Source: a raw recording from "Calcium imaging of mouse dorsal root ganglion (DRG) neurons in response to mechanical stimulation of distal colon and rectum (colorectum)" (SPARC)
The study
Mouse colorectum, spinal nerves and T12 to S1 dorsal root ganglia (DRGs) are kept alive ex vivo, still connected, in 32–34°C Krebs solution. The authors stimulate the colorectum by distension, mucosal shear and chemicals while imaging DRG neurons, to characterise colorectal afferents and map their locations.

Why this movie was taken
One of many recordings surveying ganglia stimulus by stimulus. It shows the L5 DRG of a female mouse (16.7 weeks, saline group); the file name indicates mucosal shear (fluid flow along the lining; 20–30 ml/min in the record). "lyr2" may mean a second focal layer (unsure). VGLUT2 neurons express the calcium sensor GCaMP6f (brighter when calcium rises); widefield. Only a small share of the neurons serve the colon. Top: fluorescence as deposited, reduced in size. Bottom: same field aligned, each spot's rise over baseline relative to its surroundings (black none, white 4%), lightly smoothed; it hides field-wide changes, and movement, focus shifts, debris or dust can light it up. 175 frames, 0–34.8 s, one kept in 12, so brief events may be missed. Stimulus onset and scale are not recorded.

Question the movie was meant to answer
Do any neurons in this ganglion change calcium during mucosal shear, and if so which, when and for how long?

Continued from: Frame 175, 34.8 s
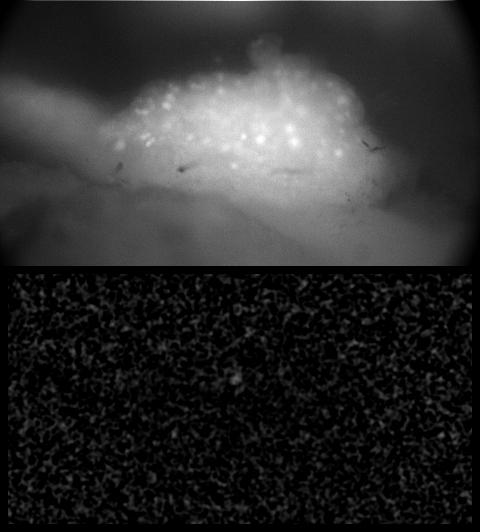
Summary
L5 sensory neurons carry signals from peripheral endings toward the spinal cord. Mucosal shear can open mechanically gated channels in colonic endings. Spikes that reach the soma admit calcium through voltage-gated channels, and GCaMP6f brightens until the calcium is cleared.

Six sites changed clearly, by small amounts and without moving. An upper-central neuron had raised calcium from 0 s, sank gradually after about 5 s and was near baseline by about 17 s. A central, probably deeper cell rose at about 9–12.5 s and 19–24 s, then from 27 s to the end. A lower-margin cell was active at about 3–8.5, 13–17 and 24–34 s. A trunk-side upper-margin cell had four main episodes, starting near 12, 17, 22 and 27 s. A far upper-margin neuron flashed near 8.6, 11, 18.6, 19.5, 23.4, 30.8 and 32 s. A cell below the cell pair was active repeatedly, most strongly at 25.4–28.2 s. A fainter site beyond the upper-central neuron was raised at about 21–30 s. The trunk shifted briefly at 4.2–4.6 s. Most neurons, including the brightest, stayed near baseline. Several sites overlapped near 11 and 27.4 s, but they started separately.

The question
The movie answers this partly. Some neurons probably changed calcium: the upper-central cell for about 17 s (0.0, 5.0 and 14.6 s frames), the central cell in three rises, the last over 7 s (28.8 and 34.8 s), the lower-margin cell for 4–10 s at a time (5.0, 14.6, 28.8 s), and the margin cells for about 0.5–5 s at a time. The nearby specks did not move enough to explain the lower-margin rises.

Whether shear drove any of them is not answered, and other evidence makes it doubtful. Stimulus onset is unknown. The far upper-margin site also flashed in three other recordings of this ganglion, two with distension and one with shear. The lower-margin, upper-central and below-pair sites each changed in a distension recording too. In an earlier study of this preparation, only 7 of 791 colorectal afferents lay in L5, and all were high-threshold muscular, not shear-sensitive (PMC6513768). Spontaneous firing or non-colonic neurons are therefore at least as likely. Staggered timing alone does not rule out shear, since afferents can differ in threshold and adaptation.

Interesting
1. The far upper-margin neuron is the best spike-like cell: it rises within a few tenths of a second, falls by half in about 0.4 s, and recurs across four recordings. It is probably spontaneously active, with moderate confidence. Recording it with no stimulus, then blocking the nerve distal to the ganglion, would show whether its spikes start in the periphery or in the soma.

2. The trunk-side marginal cell began its four main episodes about 5 s apart, but smaller rises near 14.6, 24.2 and 25.6 s and the lack of a fifth near 32 s weaken any rhythm. A rocking edge is unlikely, since the brightening had no dark partner and did not follow tissue movement. Earlier preparations had nifedipine in the bath (PMC6513768), which should damp gut contractions if used here. Intrinsic bursting is a guess; recording gut pressure while imaging would test it.

3. The upper-central, central and lower-margin cells change over seconds, far more slowly. In this preparation single spikes were resolved up to about 4 Hz and merged into a raised level at 8 Hz (PMC6513768), so a smooth plateau could mean faster firing. Slow mitochondrial release or a local focus drift is also possible. I am fairly sure the speeds differ, but unsure why. Recording spikes from the same soma while imaging, then blocking mitochondrial exchange, would test this.

4. The clearest changes did not come from the brightest somata, so resting brightness predicted activity poorly here. Those cells may serve other targets, or indicator level and depth may dominate. Retrograde tracing from the colon and a high-potassium challenge would show which cells are colonic and able to respond.

